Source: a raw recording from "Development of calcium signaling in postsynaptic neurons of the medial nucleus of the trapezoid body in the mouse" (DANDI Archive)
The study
The MNTB is an auditory brainstem relay of glycinergic neurons, each driven by a giant glutamatergic synapse, the calyx of Held. The authors imaged calcium in slices from mice aged one day to three weeks (hearing onset about day 12) while giving receptor agonists or electrical stimulus trains.

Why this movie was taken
It is one of many recordings made to compare calcium signalling through different receptors across ages. Here AMPA, an agonist of AMPA-type glutamate receptors, was applied to a slice from a male mouse at postnatal day 21. Widefield GCaMP fluorescence (brighter when calcium rises). Left: fluorescence, not bleach-corrected. Right: dF/F against each pixel's first 40 s, smoothed and roughly bleach-corrected (dark grey no change, black -4.7%, white +14.1%). There, paired light and dark edges suggest tissue movement, slowly darkening cells may be bleaching, and horizontal bands or uniform shifts may be optical. Motion is not corrected. 100 frames, every second raw frame, about 6 s apart, 0 to 594.9 s; pixels binned 4x4. Scale, drug timing and dose are not recorded; the view may be rotated or mirrored. The recording was not chosen for its content and may be uneventful.

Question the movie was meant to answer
Does calcium in MNTB neurons at this age change when AMPA is applied, and if so, when and in which cells?

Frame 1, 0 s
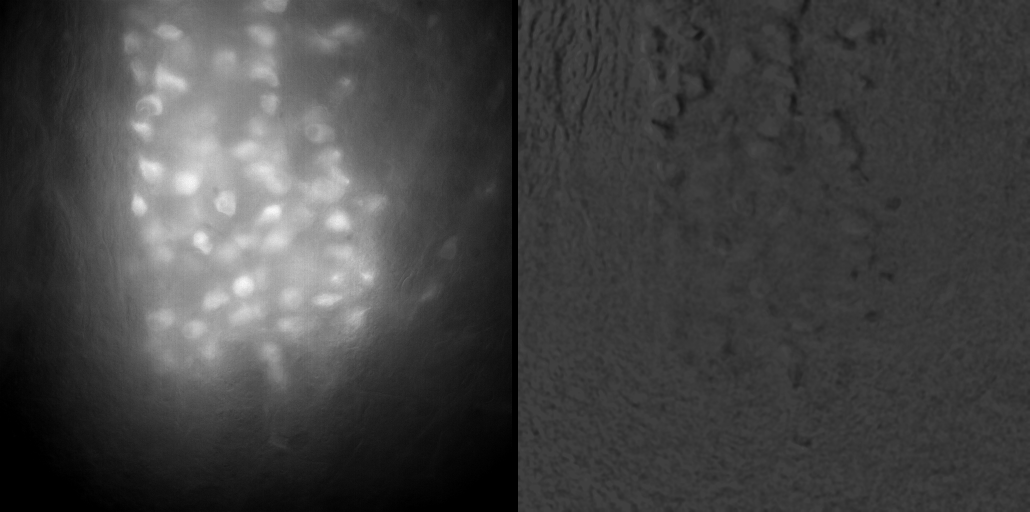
The principal neurons of the MNTB are at rest here, as far as one frame can show. Dozens of GCaMP-bearing somata, rounded and closely packed, sit in a diffuse haze that probably combines neuropil with out-of-focus cells, flanked by dimmer, fibrous-looking tissue. Each neuron normally receives one calyx of Held, whose glutamate opens fast AMPA receptors on the soma; the spike that follows drives glycine release onto auditory targets, turning excitation into precisely timed inhibition. The calyces are not visible here.

Applied AMPA bypasses the calyx. Calcium could enter through calcium-permeable AMPA receptors or through voltage-gated channels opened by depolarization, while buffers, pumps and mitochondria work to clear it. By P21, after hearing onset, strong low-threshold potassium currents known from other work usually restrict these neurons to few spikes during sustained depolarization, and AMPA desensitizes its own receptors, so the response could be modest.

No soma stands out with raised calcium: dF/F is near zero across the nucleus, and the dark crescents along cell borders fit slight tissue displacement. Some somata look ring-like, probably with GCaMP excluded from the nucleus, while others look filled and brighter. Those differences could reflect expression, focus, resting calcium or cell health, so brightness alone does not identify active neurons.

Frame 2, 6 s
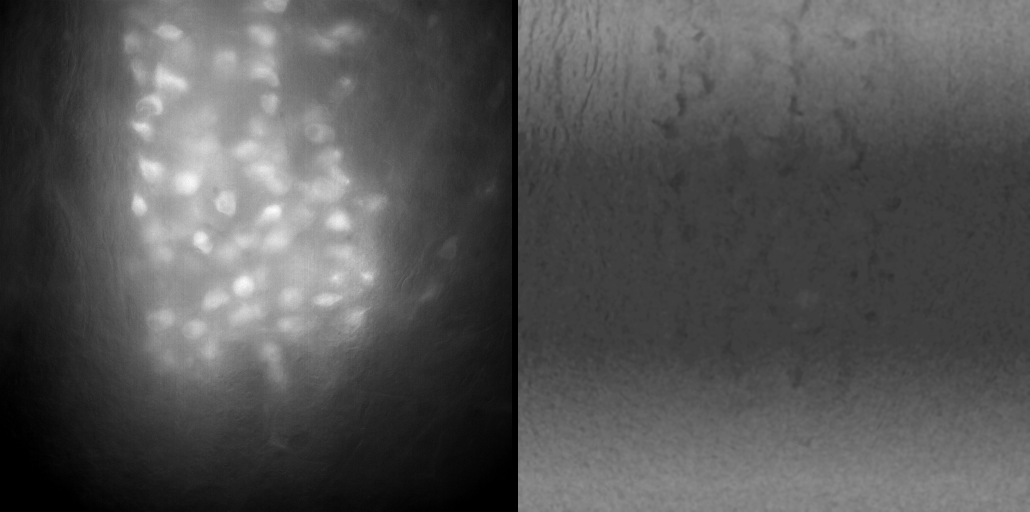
The MNTB neurons still appear to be at rest, with no calcium rise that can be assigned to the population. The broad dF/F increase runs in straight bands across the neurons and the dim fibrous tissue alike, ignoring the borders of cells and nucleus, so it is almost certainly optical. AMPA acting on these neurons should instead raise GCaMP fluorescence within individual somata, probably with some signal in the surrounding neuropil, and the somata show no such pattern here.

One soma in the distal part of the cluster, away from the banded areas, is very faintly lighter than its neighbours. A small spontaneous calcium rise is possible, but a change this weak in a single frame could equally be noise or a slight focus shift, so it is only a cell to watch. The dark crescents at cell borders persist in place, still fitting slight displacement of the tissue relative to the baseline average rather than falling calcium.

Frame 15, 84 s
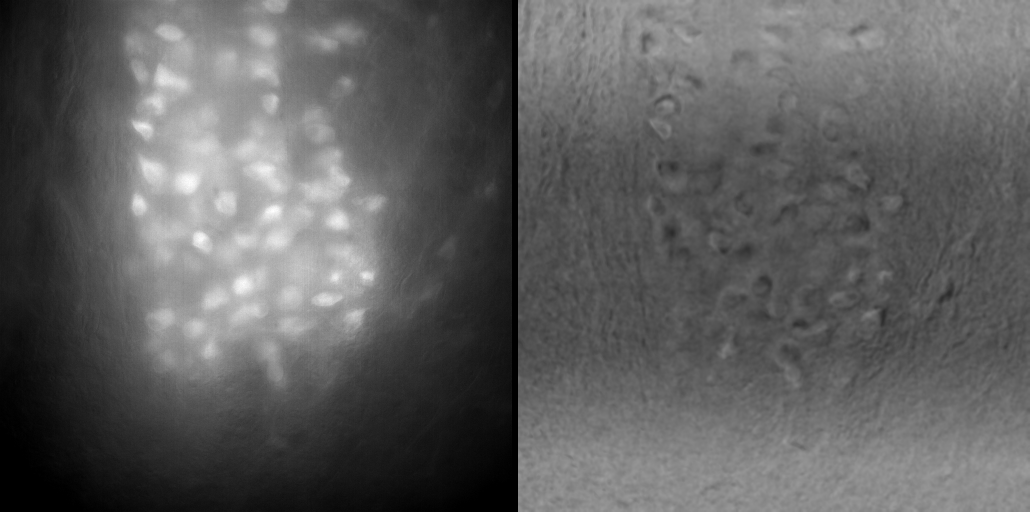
The MNTB neurons still show no convincing calcium response; what changes is the position of the tissue. From about 30 s, and clearly by 48 s, somata across the nucleus gain paired light and dark edges, and the fibrous tissue beside them takes on the same relief. The pattern then persists and strengthens slightly. Calcium entry through AMPA receptors or voltage-gated channels should instead brighten whole somata. Lateral drift, probably with a focus change, fits better: a ring-like soma on the nucleus's flank now looks filled, so the ring-versus-filled differences noted earlier depend at least partly on focal plane.

Slice settling or a change in perfusion could cause this, and swelling from ion and water entry during AMPA exposure is possible, but without drug timing neither can be tied to the agonist. Small calcium rises in single cells could hide in the relief. The faintly light soma seen at 6 s did not stay light, so it was probably noise.

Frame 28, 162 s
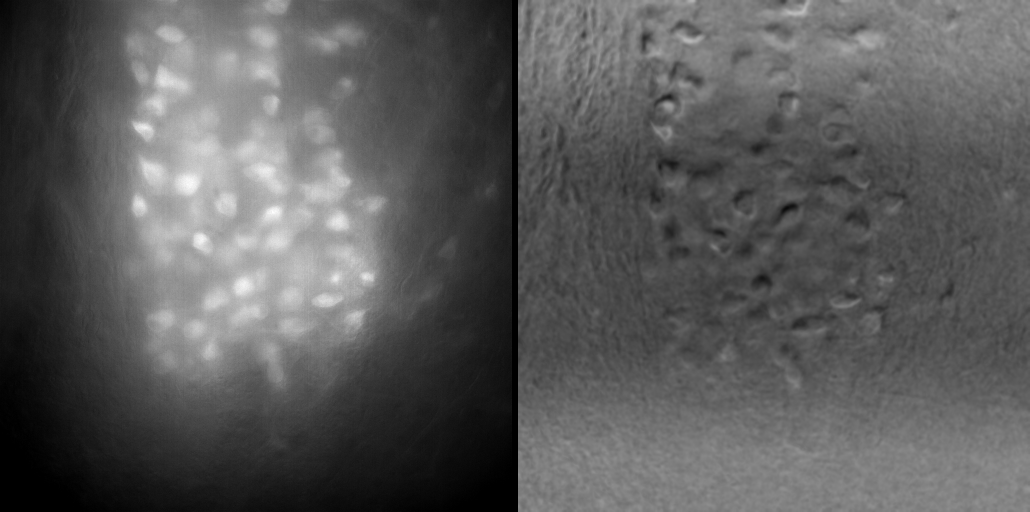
The MNTB neurons still show no calcium response that can be separated from tissue movement. Between 120 and 138 s the slice appears to have shifted further: many somata gained a stronger dark edge on one side and a light edge on the side toward the distal end of the cluster, as expected if they moved that way. Relief in the fibrous tissue deepened on one flank but softened on the other, so the slice is probably deforming or tilting as well as sliding. A calcium rise driven by AMPA receptors would not explain relief in fibers and somata alike.

One soma at the distal flank is lighter across most of its body from about 108 s, most clearly at 138 s, and weaker by 162 s. Calcium entry is possible, but its persistent dark border and the field-wide lightening at 138 s make movement or focus at least as likely. AMPA may not have arrived yet, or the response may be too small to separate from motion.

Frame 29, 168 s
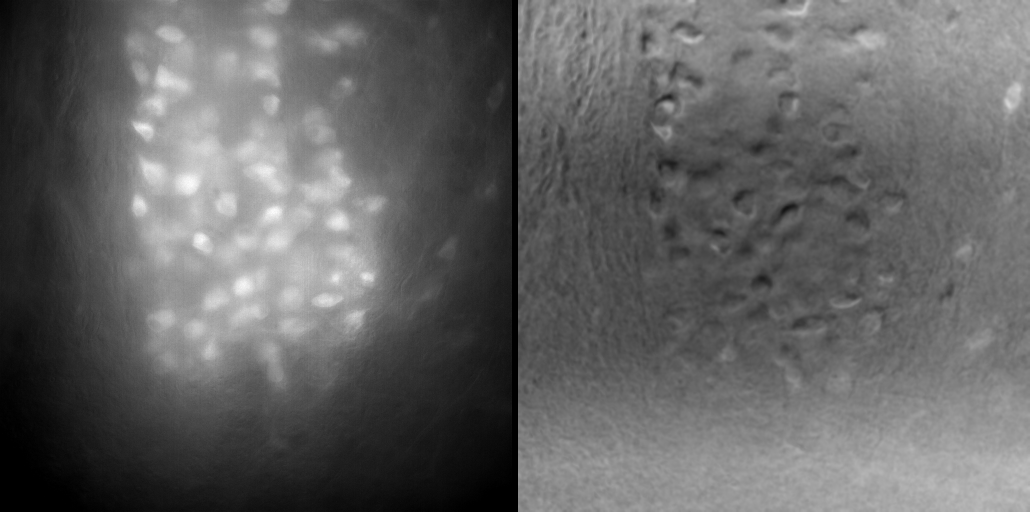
Calcium now appears to be rising in a few scattered cells outside the main MNTB cluster and in the tissue around them, the first change in this movie that looks cellular rather than mechanical. Within one 6 s step, a cell far out on one flank brightens strongly across its body, two others nearer the nucleus brighten more weakly, and a faint round one appears just beyond its distal end. They lack the strong paired edges of displacement, and the relief on neighbouring MNTB somata hardly changes, so a new tissue shift is unlikely.

The fibrous tissue on the same flank lifts by about 2% as well, while the far side of the nucleus and the fibres beyond it barely change. That smooth gradient runs across the field rather than in the straight bands of the optical steps, so neuropil or out-of-focus cells on this flank probably share the rise.

Near-simultaneous onset in separated cells suggests AMPA has arrived, perhaps first on this side, though spontaneous or network activity remains possible. The bright cells may be neurons of neighbouring periolivary regions, which perhaps fire more persistently or carry more calcium-permeable AMPA receptors. Glia cannot be excluded: in the olfactory bulb, bath AMPA raises calcium in astrocytes [PMC5359673]. The packed MNTB somata show no matching rise, but bright haze would dilute their dF/F.

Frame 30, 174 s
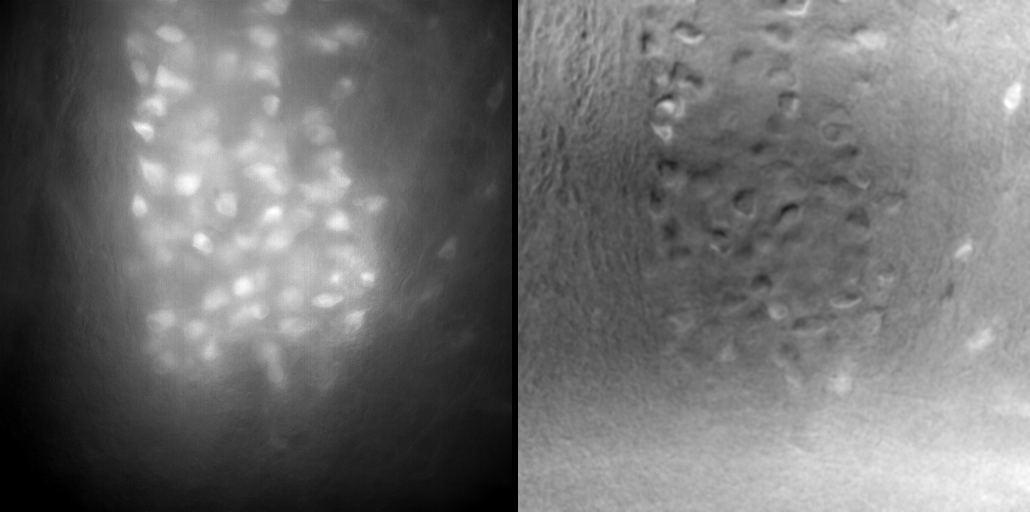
Calcium keeps climbing in the cells outside the nucleus, and the rise is now spreading through the tissue into the MNTB. The two cells on the near flank and the round one beyond the distal end all brighten clearly across their bodies, while the far-flank cell, first to become strong, climbs further. A rise that builds over two successive frames in separated cells makes noise unlikely and fits sustained calcium entry, probably driven by AMPA arriving in the bath.

Inside the cluster, one distal soma turns light across most of its body while its neighbours keep their displacement edges, so a local calcium rise is likely. A soma on the opposite flank brightens just as abruptly as a crescent, the shape its labelled cytoplasm had at rest, with no shift of the tissue in this step, so calcium entry is likely there too. Most principal neurons still show no distinct rise, perhaps through strong potassium currents, calcium buffering or desensitization.

The surrounding tissue brightens broadly, and the gain is graded: about 5% above its level at 162 s in the outer fibres of the early-responder flank, 2% in the near side of the nucleus and 1% or less across the far side. Optical steps in this movie cross the field in straight bands without such a sideways gradient, so this is probably calcium in neuropil and out-of-focus cells.

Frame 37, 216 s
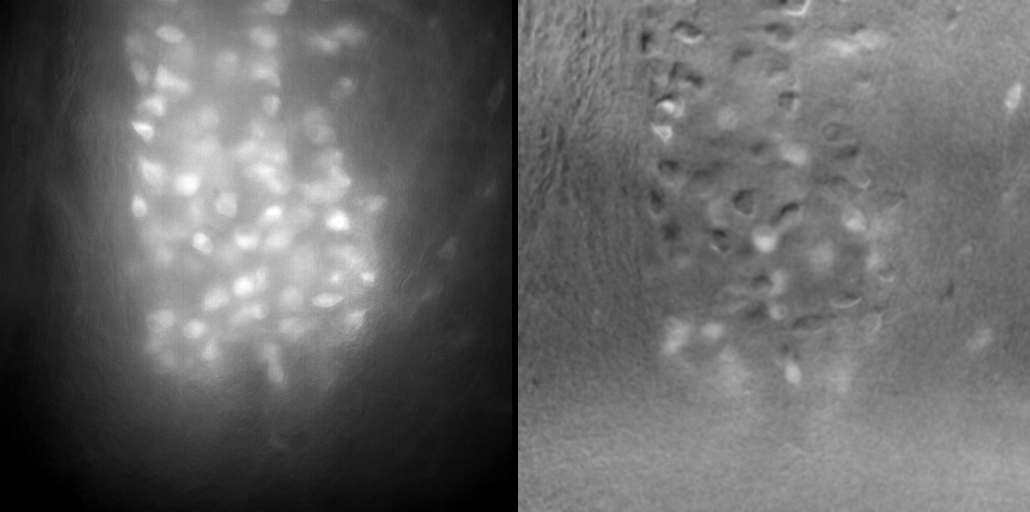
A calcium rise has swept through the tissue from the early-responder flank, and MNTB neurons themselves now respond one after another. The broad lightening reaches half its height at about 171 s in that flank's outer fibres, 176–180 s across the nucleus and 183 s in the fibres of the opposite side, while its peak falls from about 6% to 1.5%. Neuropil and out-of-focus cells probably carry it, and it has largely faded from the fibres by 216 s. Such an ordered spread fits AMPA advancing across the slice, or activity recruited from that side.

A round soma in the proximal half of the nucleus lights up at 180 s. By 204 s a central soma and an elongated cell at the distal tip brighten throughout their bodies. A pair at the distal corner and a blurred, probably deeper soma strengthen by 210 s, and several more, including one near the early-responder flank, join by 216 s. Their neighbours keep unchanged displacement edges, so movement cannot explain it.

The near-flank cell that peaked at 174 s loses half its extra signal within about 15 s, and a cell beside the nucleus's proximal part peaks around 186 s and is half gone by about 205 s. Clearance has therefore overtaken entry there, through receptor desensitization, channel inactivation or falling agonist.

Staggered somatic onsets could reflect different depths or thresholds; potassium currents or buffering may delay responses rather than prevent them. Many principal neurons still show no clear rise.

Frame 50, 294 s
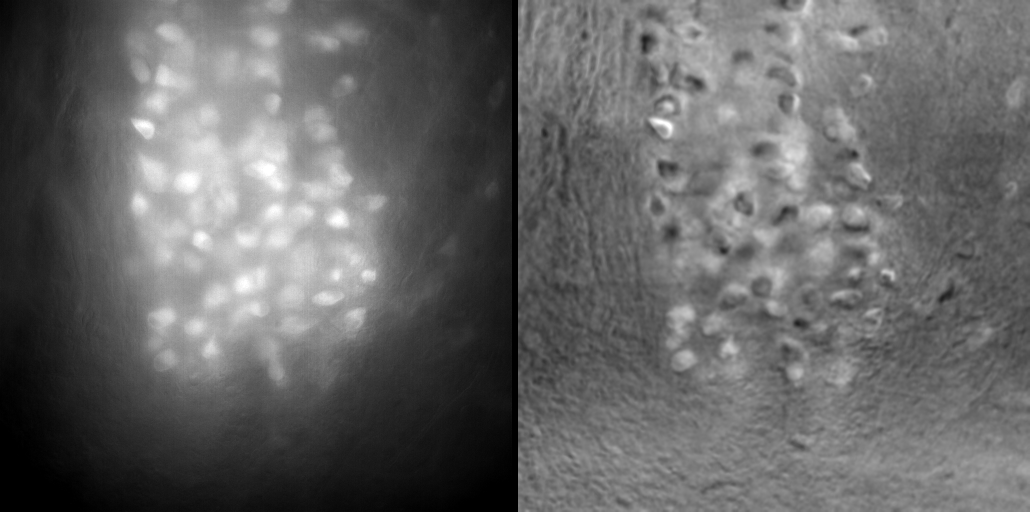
Calcium climbs a second time, now mainly within the MNTB: the nucleus as a whole brightens from about 1% to more than 4% above its level before the response, while the fibres on the early-responder flank hardly rise. The gain is strongest in a mid-cluster patch, where it builds from about 240 s and probably comes from neuropil and deeper neurons, as the labelled nucleus is far more affected than either fibre tract.

Individual somata keep joining while earlier ones recover. In the distal corner a lower soma becomes clear by about 246–252 s and the group stays bright. Of two neighbouring somata toward the early-responder flank, one had risen by 228 s and slowly declines; the other begins at about 258 s and is still rising. The central soma fades against its surroundings, as does the far-flank cell, so extrusion and uptake have probably overtaken entry there. Responses in MNTB somata last one to two minutes, much longer than the quickest one outside the nucleus.

Tissue movement resumes, however, at about 240 s and again by 270 s, giving fibres new relief and many somata dark centres with light rims. A focus change, perhaps with AMPA-induced swelling, fits this, so the distal-tip cell's dip and return and some new brightening are uncertain.

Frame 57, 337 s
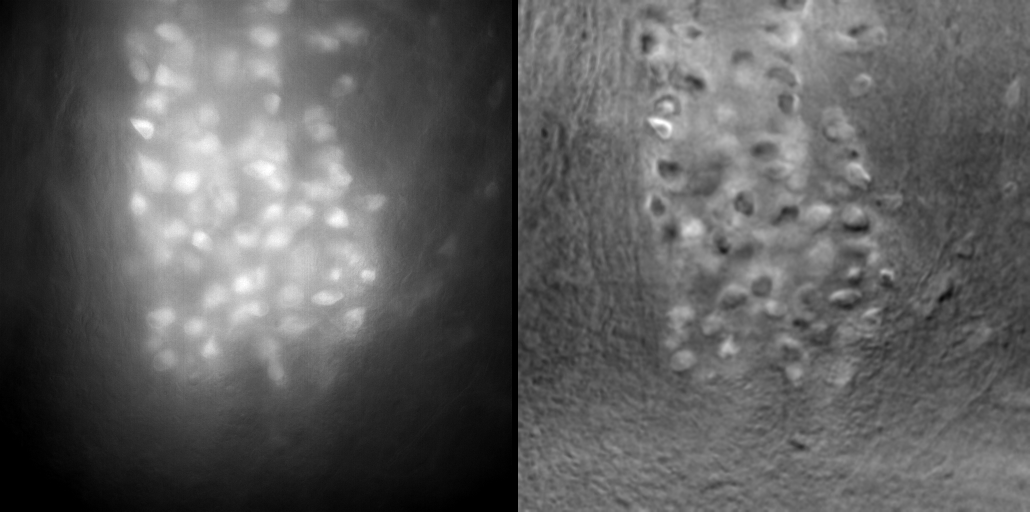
The MNTB now combines falling calcium in the tissue with late recruitment of single neurons. The mid-cluster patch peaks near 300 s and loses over a third of its rise by 337 s, beyond the mild darkening of the fibres beside it, so calcium is probably falling in neuropil or deeper neurons there. In the distal corner, the upper somata of the group that had stayed bright lose much of their signal, while a neighbouring soma stays light. Extrusion and mitochondrial uptake are probably outpacing entry, as AMPA washes out or its receptors stay desensitized.

Against this trend, several somata brighten. The strongest lies just inside the flank opposite the early responders; it starts rising by about 300–312 s and is bright across its body by 337 s. A distal soma lightens by 312 s, and two blurred ones, in the middle and in the proximal half, follow by 324–337 s. Their neighbours keep their edges unchanged, so calcium entry is likelier than movement. Such late onsets fit slow drug penetration or a delayed threshold crossing, but spontaneous activity is possible.

The two somata near the early-responder flank both stay lighter than their surroundings; the one that responded earlier has a stronger dark edge, so displacement partly obscures its calcium.

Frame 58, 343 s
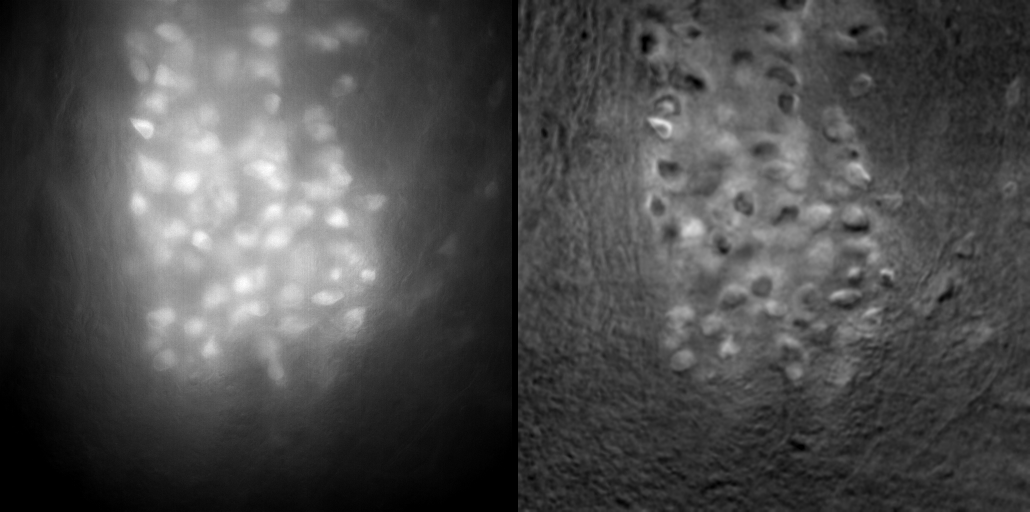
The MNTB neurons hold the calcium pattern they had at 337 s, with no new soma recruited and no recovery that can be separated from a dimming of the field. The distal-corner somata, the late responder just inside the opposite flank and the cell at the distal tip all remain lighter than their surroundings, and the displacement edges around them keep their form.

The dimming within one 6 s step lies in straight bands across the proximal and distal ends, reaching nearly 5% at the proximal end, and almost spares the middle of the field. Inside each band, nucleus and fibres lose the same fraction of their light. Calcium clearance would follow cell borders and proceed at different rates in different neurons, so a change in illumination or detection is likelier. It leaves the contrast between nucleus and neighbouring fibres unchanged, and so does not weaken the case for the earlier calcium rise in mid-cluster neuropil or deeper neurons, which built up over a minute without this banding.

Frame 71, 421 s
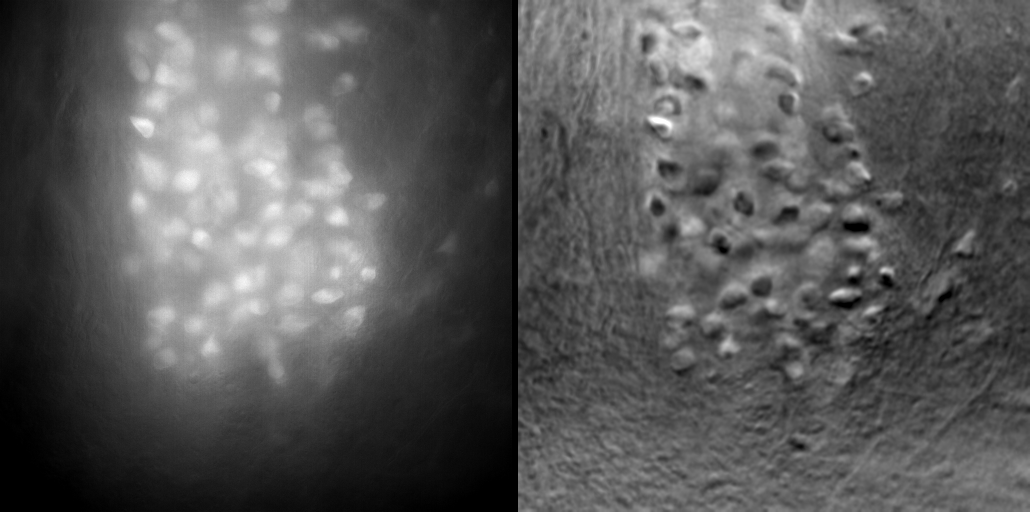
Calcium recruitment has not ended in the MNTB: several neurons join very late while earlier responders recover. Near the proximal end, a broad, blurred soma, probably below the focal plane, lightens across its body from about 348 s, and a fainter one beside it follows from about 380 s. Two somata on the early-responder flank of the nucleus brighten between 343 and 360 s as whole round bodies, though edges nearby also deepen then. A blurred soma at the opposite edge emerges from about 380 s. Such scattered, slow onsets fit delayed AMPA access or threshold crossing, though spontaneous calcium entry is possible.

The late responder near that edge soma fades after 355 s, but much of the decline is shared with the tissue around it, so clearance there is only partial. The distal-corner somata also weaken.

Outside the nucleus, the near-flank cell among the fibers that was among the first to respond at 168–174 s and had recovered brightens a second time from about 355 s and stays light. Renewed entry is possible, yet its outline and the neighbouring relief have also sharpened, so a focus change could contribute. The straight-edged lightening beyond the nucleus is optical. Most principal neurons still show no separable rise.

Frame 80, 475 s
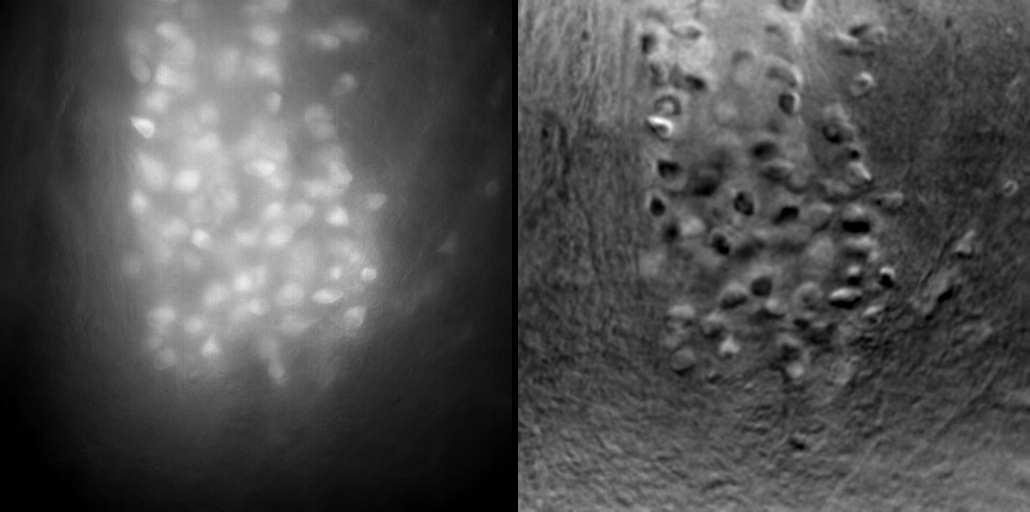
The MNTB is now mostly recovering or holding, with no new neuron clearly recruited. The blurred proximal soma that joined around 350 s is losing contrast gradually against the tissue beside it, so calcium is probably falling there over a minute or more, as in earlier responders. The two somata on the early-responder flank, the distal-corner somata and the re-brightened cell among the fibers also weaken. Displacement edges barely change, which makes movement an unlikely cause, but the whole field dims from about 457 s, so only the part of each decline that exceeds its surroundings can be read as clearance.

The other late, blurred soma, at the opposite edge, still stands out faintly, perhaps because entry continues or its calcium clears slowly. Many somata keep dark centres that deepen slightly along with the field; bleaching or loss of focus, which also blurs the nucleus slightly, explains this better than calcium falling below rest. Most principal neurons still give no separable response.

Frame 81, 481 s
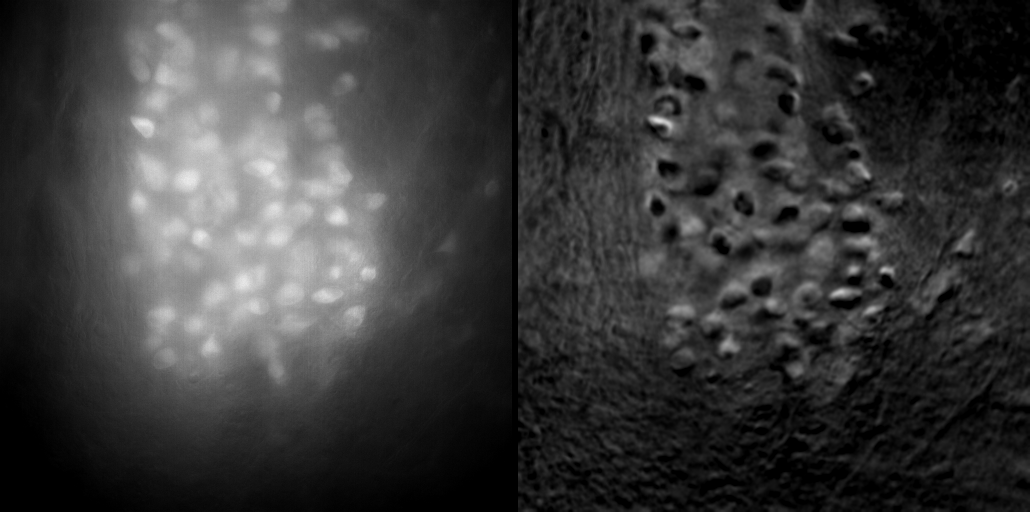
The MNTB neurons hold their calcium pattern over this step; no soma is newly recruited and no recovery can be assigned to a particular cell. Two lower distal-corner somata, the distal-tip cell and the blurred late responder at the edge opposite the early responders stay lighter than the tissue beside them, whereas an upper distal-corner soma that was strong around 228 s no longer stands out, so calcium has probably returned close to rest there. The displacement edges keep their form, so the slice has not moved appreciably.

The field dims abruptly in straight bands at its proximal and distal ends, by up to 7%, and by well under 1% in the middle, as at 343 s. Neurons and fibres within a band lose the same fraction. Calcium extrusion would not act so evenly on labelled neurons, fibres and cell-poor tissue within 6 s, so a change in illumination or detection is likelier. It adds nothing to the responders' contrast with their neighbours, and the darker somata give no evidence that their calcium fell below rest.

